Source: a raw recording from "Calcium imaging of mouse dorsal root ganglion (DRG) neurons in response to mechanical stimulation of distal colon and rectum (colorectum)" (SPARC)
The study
Colorectum, spinal nerves and DRGs are kept connected ex vivo in warm Krebs solution. The collection was made to characterise how colorectal sensory neurons respond to mechanical (distension, mucosal shear) and chemical stimuli, and where they lie in thoracolumbar and lumbosacral DRGs.

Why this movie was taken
It is one recording of many, not chosen for its content. It shows the S1 DRG of mouse 20200206 (female, 16.7 weeks, saline group). The file name indicates mucosal shear, fluid flow along the colorectal lining; onset times are not recorded. VGLUT2 sensory neurons express GCaMP6f (brighter when calcium rises); only a small share of a ganglion's neurons serve the colon. Top: widefield fluorescence, reduced in size. Bottom: same field, aligned, showing each spot's rise over baseline relative to its surroundings (black none, white 4%), lightly smoothed. It hides whole-field changes; focus shifts, movement or drifting debris can also light it up, and rings or crescents during shifts are probably dust on the optics. 175 frames, 0 to 34.8 s, about 0.2 s apart; one in 12 of 2100 kept, so brief events may be missed. Scale not recorded; the record's pixel size and frame rate don't fit this file.

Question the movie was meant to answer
Do any neurons in this ganglion change calcium during mucosal shear, and if so, where and when?

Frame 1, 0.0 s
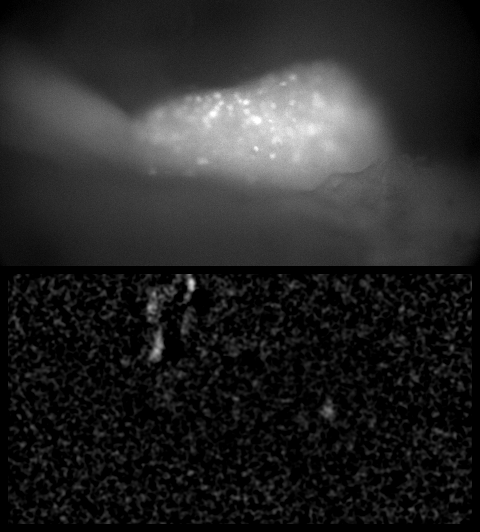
The S1 ganglion houses the cell bodies of sensory neurons, each sending one branch to peripheral tissue and another toward the spinal cord. A few of them serve the colorectum. Flow along its lining should deform endings in or near the mucosa; if mechanically gated channels depolarise them enough, spikes travel up the nerve and invade the soma, where voltage-gated channels admit calcium and GCaMP6f brightens. In other GCaMP recordings, such signals rise quickly and decay over a second or so, outlasting the spikes. The experiment asks which somata, if any, do this during shear.

The ganglion now looks largely quiet. Its bright, round somata, crowded along one flank and scattered elsewhere, stand out by resting fluorescence, which reflects indicator expression, depth and resting calcium together, so brightness alone does not mean firing. A nerve or root continues from its narrow end. Almost none of these cells rises above baseline. One faint, compact rise lies within the broader half of the ganglion and could be a neuron with raised calcium, though a single frame cannot show whether it is rising, decaying or just noise or movement. The stronger elongated streaks lie mostly in the bath beside the narrow end, outside the neuron-rich tissue, so they are probably drifting debris. Whether shear has begun is unknown.

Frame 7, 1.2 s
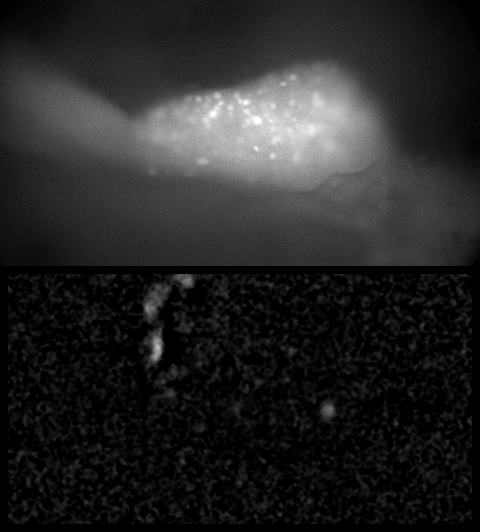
One neuron in the broader half of the ganglion probably holds its calcium above baseline. The faint rise noted earlier stays compact, roughly soma-sized and in place for the whole 1.2 s, so single-frame noise is now unlikely. It looks slightly clearer than at the start, but the first frame is noisier, so I would not call this a new rise. A single short burst would probably have started to fade by now; the plateau fits repeated firing, with each spike topping up soma calcium as pumps clear it, or a slow change unrelated to spikes. A small focus shift could also mimic it, although neighbouring somata do not brighten with it.

A second, much fainter spot appears mid-ganglion for a few frames and nearly vanishes by 1.2 s, too close to the noise to count as a response. The bath streaks change shape and position, supporting drifting debris. With no onset seen, nothing yet ties the steady cell to shear.

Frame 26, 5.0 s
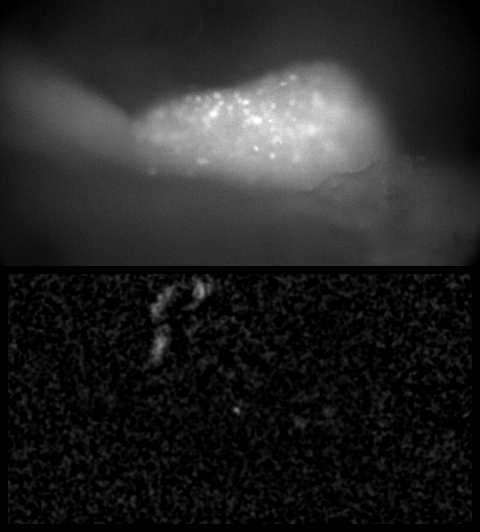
The neuron in the broader half of the ganglion now returns to baseline: its rise holds until about 3.8 s, is clearly weaker at 4.4 s and is nearly lost in the noise by 5.0 s. A plateau of nearly four seconds followed by a fall within about a second fits repeated spiking that stops or slows, after which pumps and exchangers clear soma calcium and GCaMP6f releases its calcium. This favours a real calcium signal over a very slow drift, although a small focus change could still contribute.

Meanwhile a small neuron in the crowded flank fires briefly. Its fluorescence climbs from about 3.0 s to nearly 8% above its earlier level at 3.8 s and is back near baseline by 4.8 s, a rise and graded fall that fit a short burst. The ganglion does not move detectably during it, so this activity looks spontaneous unless the stimulus is already acting.

The mid-ganglion spot I had set aside as near noise also returns at the same place, faint at 3.2 s and clearer by 4.4 and 5.0 s. It is small, so it may be a small soma, part of one, or a moving edge. The different timing of these three signals argues against one shared input, and none can be tied to shear.

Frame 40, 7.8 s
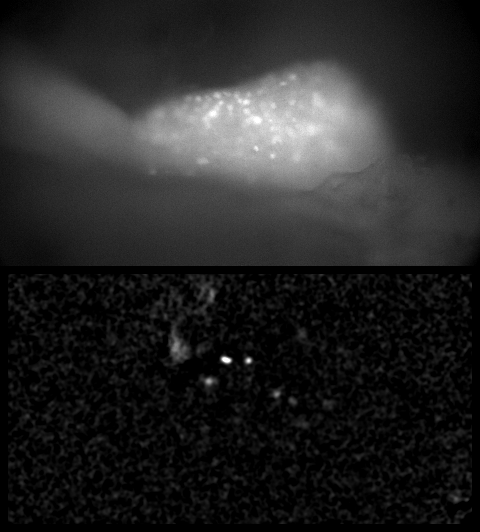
Several neurons now raise their calcium in quick succession, the clearest sign so far of recruitment in this ganglion. Between 5.4 and 6.0 s, two somata in the crowded flank, another near this pair and one deeper in the ganglion all rise above baseline; one of the pair is the cell that fired briefly at 3.8 s. The other flank cell climbs steadily to about 16% above its earlier fluorescence by 7.8 s, at the display ceiling, fitting sustained firing that admits calcium faster than it is cleared. Its partner reaches about 10% by 6.2 s and then creeps upward, whereas the deeper cell peaks around 6.6 s and then weakens, as if its firing slows. The earlier mid-ganglion spot fades in place by 7.8 s, making a small soma likelier than a moving edge.

The whole ganglion shifts by a small fraction of a soma width at about 5.2 s, just before these onsets, and then roughly holds its new position. That suggests a mechanical disturbance of the preparation, possibly shear starting and tugging on the nerve. The shift alone is too small to produce such rises, and the strongest cell keeps climbing for over two seconds after it, one cell rises while another falls, and most neighbours stay unchanged. The near-simultaneous onsets therefore suggest a shared input, with the different time courses reflecting firing or adaptation.

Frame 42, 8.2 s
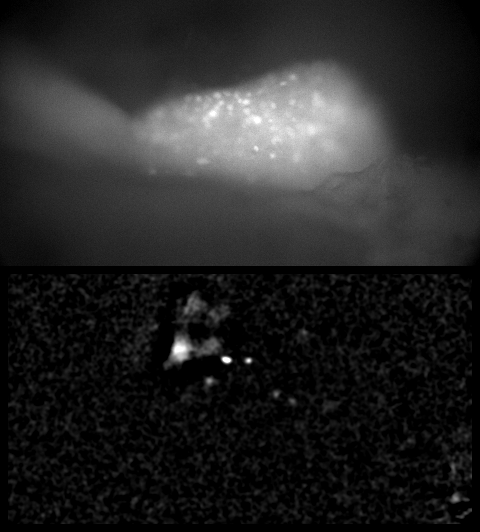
The responding neurons hold their separate courses over this 0.4 s, and one more soma weakly joins them: a spot beside the deeper cell, toward the broader end, has emerged since about 7.6 s. The strongest flank neuron stays at the display ceiling with its fluorescence nearly level at about 16% above its earlier value, and its partner remains raised, so both somata still carry high calcium, probably because spikes keep admitting it. The cell near the pair and the deeper one are slightly weaker, as expected if their firing is slowing and calcium is being cleared. The map subtracts local surroundings, so the bright patch nearby could lower the flank readings a little.

That patch is the largest change, but it is probably not neural. It spreads over several soma widths in the bath just outside the crowded flank, changes outline between frames and has no soma beneath it, fitting out-of-focus debris moving there. If fluid motion is carrying it, it could reflect flow or disturbance of the bath, but it is no evidence of shear inside the colorectum.

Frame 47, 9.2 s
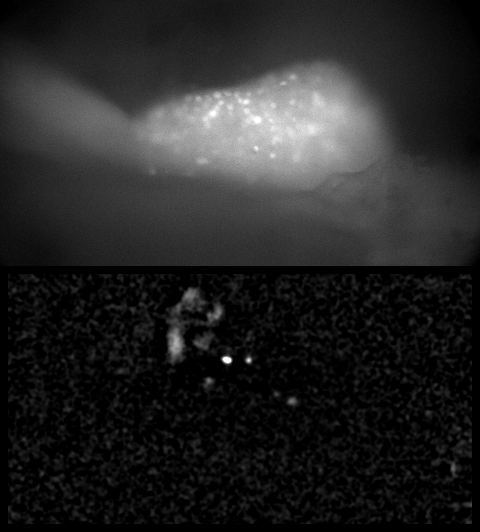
The ganglion's responders are now swapping roles: the deeper neuron nearly returns to baseline while a spot beside it, toward the broader end, rises. The deeper cell weakens from 8.4 s and is only slightly above noise by 8.8 s, fitting firing that has slowed or stopped while pumps clear the remaining calcium. Its neighbour, faint at 8.2 s, becomes clear by 8.8 to 9.0 s and stays up, probably a soma beginning or resuming firing. A slight movement could trade brightness between such close spots, but the flank neurons hold their positions and levels.

The strongest flank neuron remains at the display ceiling, its partner stays high, and the cell near them keeps a moderate, slowly weakening rise. Activity lasting over three seconds in the pair fits sustained or slowly adapting firing, although the drive remains unknown. The bath patch weakens and changes outline after 8.8 s without the pair following it, so their signals are unlikely to be its by-product.

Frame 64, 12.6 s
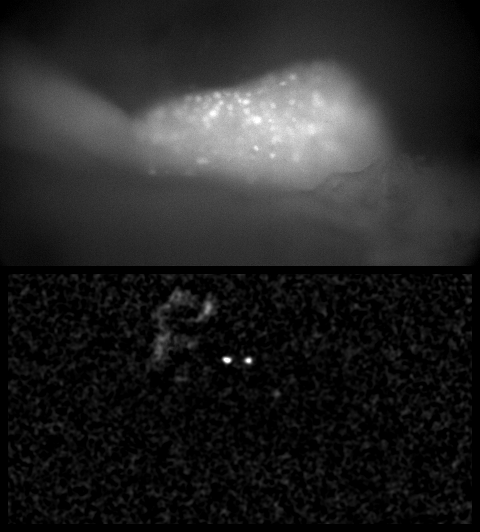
The flank pair now carries most of the ganglion's response while the weaker responders drop out. The strongest neuron still reads at or near the display ceiling, but beneath it the cell has passed its maximum: its fluorescence stands about 18% above the earlier level near 9 to 10 s and falls toward 14% by 12.6 s. Its partner climbs from a moderate rise to its own peak of about 14% near 11.4 s and holds roughly that level. More than six seconds of raised calcium fits sustained firing, with the stronger cell adapting first. The cell near them dips, briefly recovers at 10.0 s, then fades and is lost by about 12 s, as expected if its firing stops and calcium is cleared.

Deeper in the ganglion, the cell I thought was returning to baseline rises again from 9.8 s, peaks near 11.5 s, then weakens. Its neighbour disappears by 10.8 s and does not return as this cell fades, so simple brightness trading is less likely. The small mid-ganglion spot seen before 7.8 s comes back between 9.8 and 12.0 s, so it is probably a weakly active soma. Several cells brighten together near 10 s, as if they share some drive. Prolonged shear could produce such mixed responses, but so could ongoing activity.

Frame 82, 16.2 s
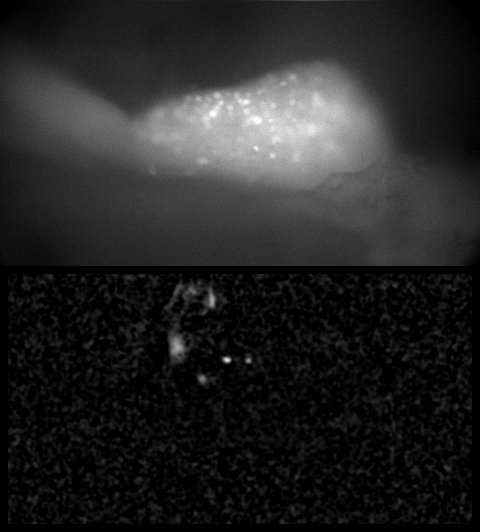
The flank pair now loses calcium together, in about the same proportion. The partner drops from about 13% to 8% above its earlier fluorescence by 15 to 16 s, and the strongest cell from about 14% to 10%; the strongest cell looks steadier mainly because the display ceiling hid its higher level. A partial fall to a lower level fits slower firing rather than silence, letting pumps lower soma calcium to a new balance.

The strongest neuron shows how this happens: its signal no longer sits on a plateau but jumps at about 13.4, 14.4 and 15.6 s and sags after each jump. Each step fits one spike or a short burst, now far enough apart for calcium to fall in between. Adaptation of the ending or a weaker drive could space them out. The ganglion stays displaced throughout, so its return to rest is not the reason.

The deeper cell weakens to near baseline by about 14 s, leaving the pair nearly alone. At 16.2 s a new soma-sized spot brightens abruptly in the crowded flank toward the narrow end. It could be a neuron starting to fire, although it lies near the shifting debris.

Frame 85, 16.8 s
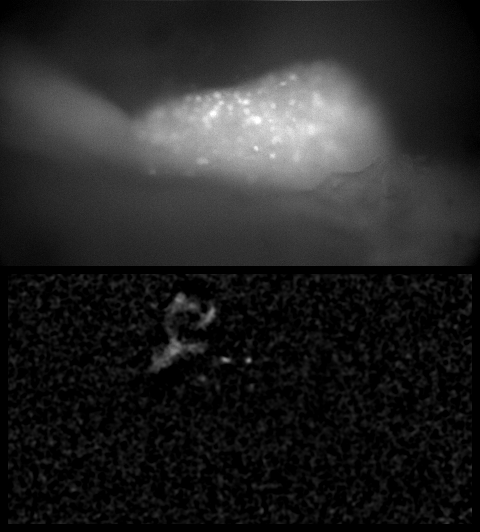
The strongest flank neuron loses calcium steadily, while its partner holds a moderate rise. After its last jump at 15.6 s the strong cell sinks in a graded way through 16.2 and 16.4 s and is clearly weak by 16.8 s, when its fluorescence is about 8% above the earlier level, down from nearly 13%. A fall spread over more than a second is what pumps and GCaMP6f produce when the next spikes are late. An arm of the moving bath debris now spreads across the tissue edge toward this cell and may distort its outline, but the fall began before that and persists when the cell is compared with distant tissue. The partner barely changes, which fits independent firing.

The new spot toward the narrow end stays fixed and soma-sized as the debris reshapes, then fades gradually over about half a second and is faint by 16.8 s. This makes a briefly active neuron likelier than debris, with the fade fitting calcium clearance after a short burst, although the debris's dark surround may also suppress it. No shared drop across the responders marks an end to shear.

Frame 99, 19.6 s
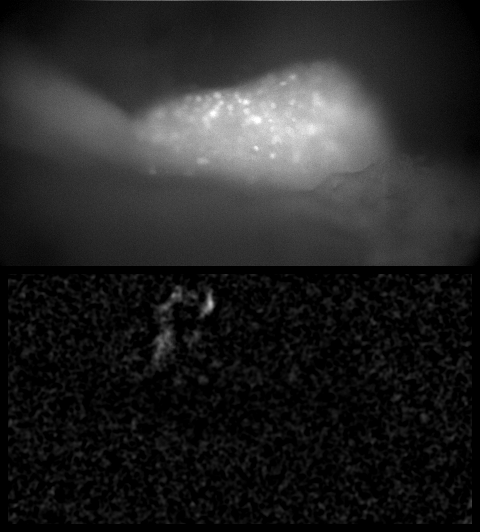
The flank pair fires once more and then loses its calcium, ending the ganglion's longest response. The strongest neuron's fall continues to 17.0 s, then it rebounds within about 0.4 s to 12% above its earlier fluorescence at 17.6 s, and sinks with a time constant of about a second to near baseline by 19.2 s. Its partner jumps slightly later, near 18.0 s, and follows a similar decay. Sharp rises with graded falls fit spikes separated by enough time for pumps to clear the soma; in other DRG recordings with this indicator, signals return to baseline within one to two seconds (PMC6513768). These last events suggest that firing thinned out before it stopped, rather than that the signals were cut off by movement.

The soma toward the narrow end also rises at 18.6 s and decays over about a second. The bath debris brightens in the same moment, but the spot's rise and fade resemble its transient at 16.2 s, so firing is likelier than a focus shift.

The pair's silence could mean that shear has ended or that its drive has adapted. The ganglion has not moved back to its starting position, which favours adaptation if that displacement marks the stimulus. The missing stimulus record leaves both open.

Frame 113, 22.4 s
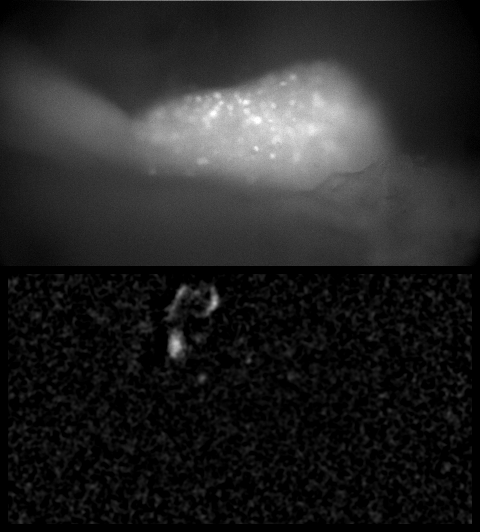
One small neuron in the crowded flank, toward the narrow end, probably fires intermittently while most of the ganglion stays near baseline. This is the recurring spot noted earlier. It jumps at 19.8 and again at 20.6 s, fades and is lost in noise by 21.6 to 22.0 s, then returns at 22.2 s. Abrupt rises followed by fades over about a second fit single spikes or short bursts followed by calcium clearance.

The nearby bath debris gathers into a brighter clump but stays bright as the spot both fades and returns, so neither drift nor background subtraction easily explains the spot.

Of the former strong pair, the strongest cell stays silent, whereas its partner flickers weakly: small rises at its site appear near 21.2 s and from 22.0 to 22.4 s, each much weaker than during the main response. The partner therefore probably still fires at a low rate, perhaps the spontaneous activity it showed before the cluster, or residual drive. That activity also argues against a lasting focus change as the reason the pair faded.

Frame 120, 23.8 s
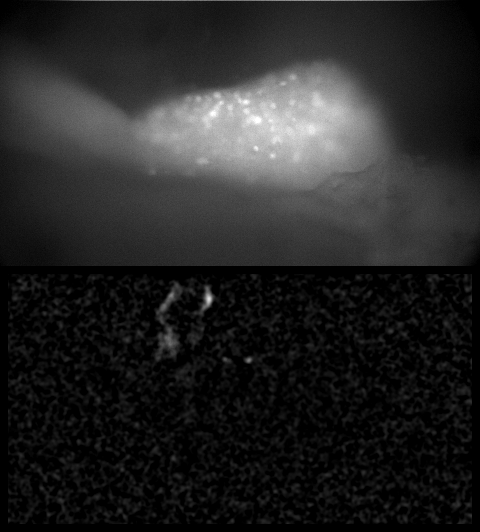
The flank pair resumes brief activity as the intermittent cell toward the narrow end falls silent. That cell weakens by 22.8 s and is lost from 23.2 s, as expected if its last burst ends and calcium is cleared. The bath debris also dims abruptly at 23.2 s, but the gradual fade began earlier.

The strongest neuron of the earlier response then reappears: its site is silent until 23.0 s, clear at 23.4 to 23.6 s and weaker by 23.8 s. Its partner, weakly active until 22.8 s, is near baseline at 23.2 s, emerges again at 23.6 s and strengthens. Both spots sit exactly where the pair lay, so these are probably the same two somata, recovered after about five seconds of near silence in the stronger one. Brief, staggered rises fit separate spikes or short bursts rather than one shared volley. The ganglion shows no new shift at this moment, so slight movement poorly explains them, but a link to shear remains unproven.

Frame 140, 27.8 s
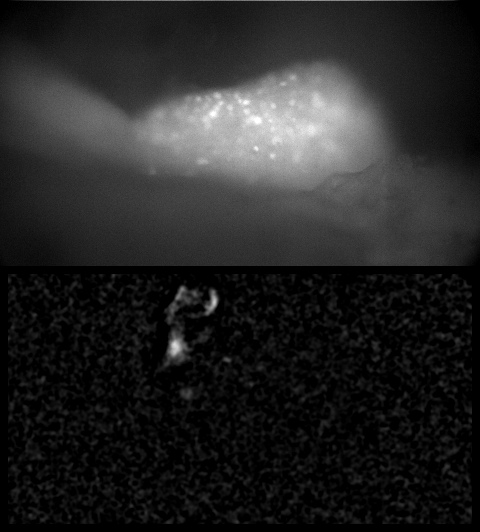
The flank pair now fires in short, repeated bursts. Both cells are bright at 24.4 s, much weaker at 25.2 s and near noise by 25.6 to 25.8 s, consistent with a brief calcium load being cleared within about a second. The partner, farther from the narrow end, fires again alone, clear at 26.0 to 26.2 s and fading by 26.6 s, with a weaker rise near 27.0 s. The stronger cell returns clearly at 27.2 s, then fades by 27.8 s. They peak almost together at 24.4 s but separately afterwards, so they may share some input while firing largely independently. The cell toward the narrow end also shows a brief rise at 25.6 s.

From about 27.0 to 27.6 s the whole ganglion settles back to the position it held before the main response, as if the mechanical disturbance has ended. The stronger cell's rise at 27.2 s coincides with this, so movement may contribute to that one event.

A broader, fainter rise, growing from about 26.2 s, lies deeper in the tissue near the narrow end, perhaps an out-of-focus soma. It lies near the brightening bath debris, so an optical change is equally plausible. No broad recruitment resembling that near 6 s recurs.

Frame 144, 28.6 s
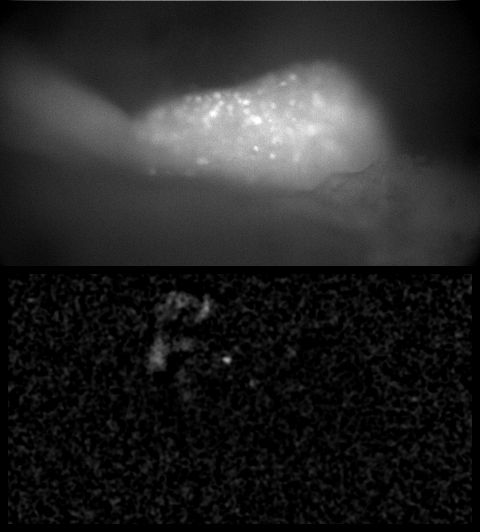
The stronger flank neuron fires again, about 1.4 s after its last clear rise. Its signal has decayed to near noise at 28.0 to 28.2 s and then jumps by about 5% between 28.4 and 28.6 s, always at the same place. That quick onset fits one or a few spikes opening voltage-gated calcium channels. Its partner shows no rise at 28.6 s, so the two are not driven together now.

The bath debris shifts and dims abruptly in the same 0.2 s, which calls for some caution. The ganglion itself hardly moves, however, and its earlier displacement has already reversed, so exposed soma edges are an unlikely cause. A decay over the next second, as after earlier rises, would favour calcium.

A fainter spot has also emerged mid-ganglion since about 28.4 s, beside a very bright soma, where slight displacement could light an edge. The broader rise deeper in the tissue fades and loses its shape as the debris dims, making a focus change or overlying debris likelier than a firing soma.

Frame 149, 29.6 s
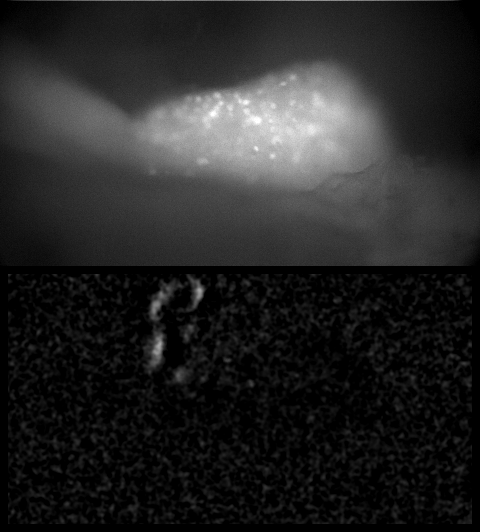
The stronger flank neuron now completes another brief calcium transient, and its time course passes the test set in the last note. Its signal is strongest around 28.6 to 28.8 s, still clear at 29.0 s, weaker at 29.2 s and close to noise by 29.4 to 29.6 s, without moving. An onset within 0.2 s or so and a graded fall with a time constant of roughly a second fit one or a few spikes admitting calcium, then clearance by pumps and buffers as GCaMP6f releases it.

The bath debris reshapes mainly by 28.8 s and then largely keeps its form while the soma fades, so it cannot account for this smooth decay, and calcium is the likelier cause. The partner shows only a faint trace near 29.0 s. The cell toward the narrow end probably fires once as well, rising abruptly at 29.2 s and fading by 29.6 s, while the faint mid-ganglion spot holds its level. Diffuse patches near the narrow end accompany the debris and are probably not somata. The ganglion is now back in its original position, so if that marks the end of the stimulus, these bursts are spontaneous or an after-discharge.

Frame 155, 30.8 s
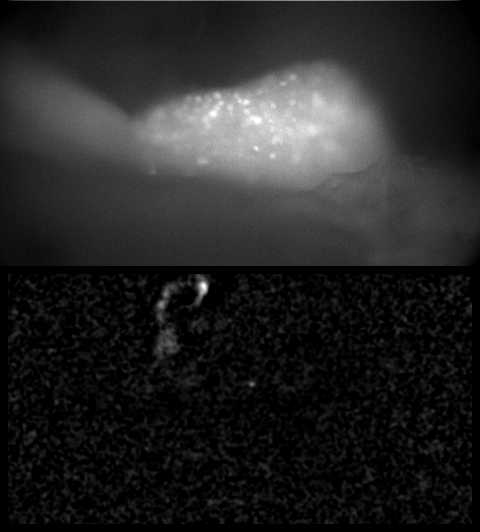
A spot in the mid-ganglion strengthens while the flank pair stays near baseline. It was already faintly raised before 29.6 s, holds that level to 30.2 s, and then climbs to its maximum near 30.8 s without moving. Calcium could do this if repeated spikes outpace clearance, but the signal differs from the flank cell's burst at 28.6 s: it creeps up over more than two seconds and has no abrupt onset.

It is not the small mid-ganglion soma active before 12 s, which lies several soma widths away. It sits beside one of the brightest somata and appeared soon after the ganglion settled back to its original position, so a slowly shifting edge is a serious alternative. Other bright somata do not light up with it, which keeps a weakly active neuron possible. The diffuse patch near the narrow end spreads and fades, which supports debris or defocus rather than a soma. One site rising alone is no broad shear response.

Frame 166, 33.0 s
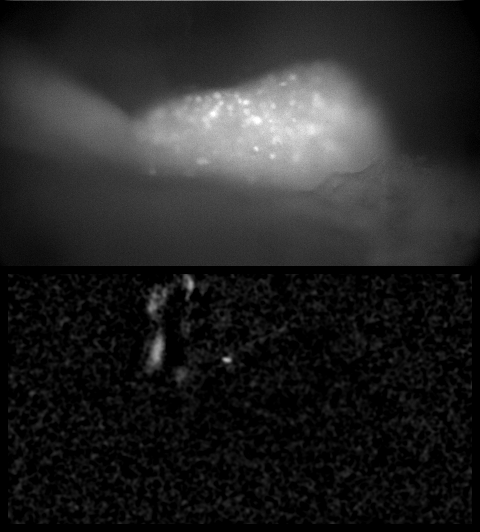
The stronger flank neuron fires two short bursts about 1.4 s apart as the mid-ganglion spot slowly fades. The flank cell jumps at 31.2 s, is still clear at 31.6 s, sinks to a faint trace at 32.0 and 32.2 s, then jumps again at the same place by 32.6 s and is stronger at 32.8 to 33.0 s. The site is the one active near 27.2 and 28.6 s and during the main response, so this is probably the same neuron, and both falls follow the same course of about a second as before. Abrupt rises and graded decays of this kind fit single spikes or brief bursts with calcium cleared in between. The ganglion stays in its original position, so movement is an unlikely cause.

The spacing, about 1.4 s within each pair of bursts and longer between them, suggests a loosely rhythmic discharge, perhaps intrinsic to the soma or its ending. Its partner stays almost silent. The mid-ganglion spot weakens gradually from 31.2 s and is only just visible by 32.6 s, slower than the flank cell's decay. Intermittent firing in a single cell still cannot be linked to shear.

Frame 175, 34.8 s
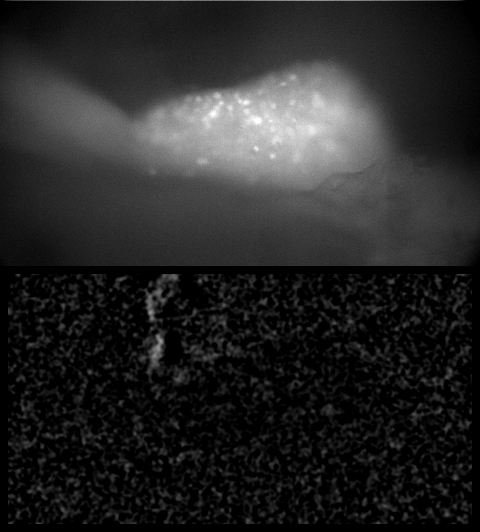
The stronger flank neuron completes its last burst and the ganglion ends the recording near baseline. Its signal is still clear at 33.2 s, weaker at 33.6 s and lost by about 34.0 to 34.2 s without moving, a graded fall of about a second that fits pumps and buffers clearing a small calcium load. The nearby bath debris changes only gradually meanwhile, making a sudden shift an unlikely cause of this decay.

A faint patch in the broader half of the ganglion grows slowly at 34.2 and 34.4 s where the first raised neuron lay at the start. It is indistinct at 34.8 s, where the final frame is noisier. Return of the ganglion to its starting position may simply be restoring the first view of that cell, so it does not count as a response.

Over the whole movie, a few neurons probably raised their calcium: a cluster from about 5.5 s, just after the ganglion shifted, with a flank pair sustained to about 18 s, then brief bursts mostly in the same pair and in one neighbour toward the narrow end. The cluster is the best candidate for a shear response, but without a recorded stimulus time, spontaneous activity remains possible.

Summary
Sensory neurons in the S1 ganglion have endings in peripheral tissue. When spikes from those endings invade the soma, calcium enters through voltage-gated channels and GCaMP6f brightens. Most of the ganglion stayed near baseline. One neuron in the broader half held a small rise to about 3.8 s, and a flank cell fired briefly near 3.8 s. At about 5.2 s the whole ganglion shifted slightly, and from 5.4 to 6.0 s several somata rose, led by a pair in the crowded flank. The stronger cell reached about 18% above its earlier fluorescence near 9 to 10 s, its partner about 14% near 11.4 s. Both then declined, the stronger one breaking into separate jumps about 1 to 2 s apart, and they fell silent or nearly so by 19 s. From 23 s the same pair fired brief bursts, the partner mainly until about 27 s and the stronger cell until 33 s. A neighbour toward the narrow end fired intermittently from 16 s. Each event rose abruptly and decayed in about a second, as single spikes or short bursts do in DRG somata (PMC6513768). The slow mid-ganglion rise near 31 s borders a very bright soma and may be an edge effect.

The off-tissue pattern moves far more than the ganglion does, so it is probably an out-of-focus object swaying in the bath.

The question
Probably yes: a few neurons change calcium, mainly in the crowded flank, chiefly from 5.4 to 18 s. Movement cannot explain this well. The shift is a small fraction of a soma width and could alter the strongest soma by only about 1%. It also stays roughly constant until about 27 s while the cells climb, decay and fall silent, and bursts continue after it reverses.

The shift may mark the stimulus. In two other shear recordings of this ganglion, at other focal depths, the ganglion is displaced from about 5.5 to 27 or 28 s, and the sites of the strongest flank cell and the deeper cell brighten just after it begins, at about 6 s. That repetition makes a link to the stimulus likely. The same sites also respond at about 6 s in a recording that is probably of distension, so they may report pressure, tugging or both rather than mucosal shear specifically. An earlier study of this preparation found no S1 neurons of the class that responds to both shear and all distension pressures (PMC6513768), which adds to this caution. Onset is not recorded and the cells are not identified as colonic.

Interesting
1. The strongest flank neuron probably adapts. A smooth plateau gives way to discrete events, then several seconds of silence, while the ganglion is still displaced. It later bursts at intervals of about 1.4 s or more after the displacement has reversed, which could be spontaneous firing or an after-discharge. I am fairly sure it is the same cell. Counting its events in all 2100 frames, with logged flow, would test this.

2. The flank partners rise together and decline in similar proportion, but their later events mostly fall at different times, and the partner also fires before the shift. They may share a drive while keeping independent spike trains, one with a spontaneous background. My confidence is moderate. Event timing at the full frame rate, and a longer baseline without flow, would test it.

3. Recruitment follows a small tug on the ganglion. Flow or gut contraction might excite endings in the gut, or pull the nerve and excite axons directly. This is a guess. Moving the nerve without luminal flow, cooling or blocking it near the gut, and blocking gut contraction would separate these.

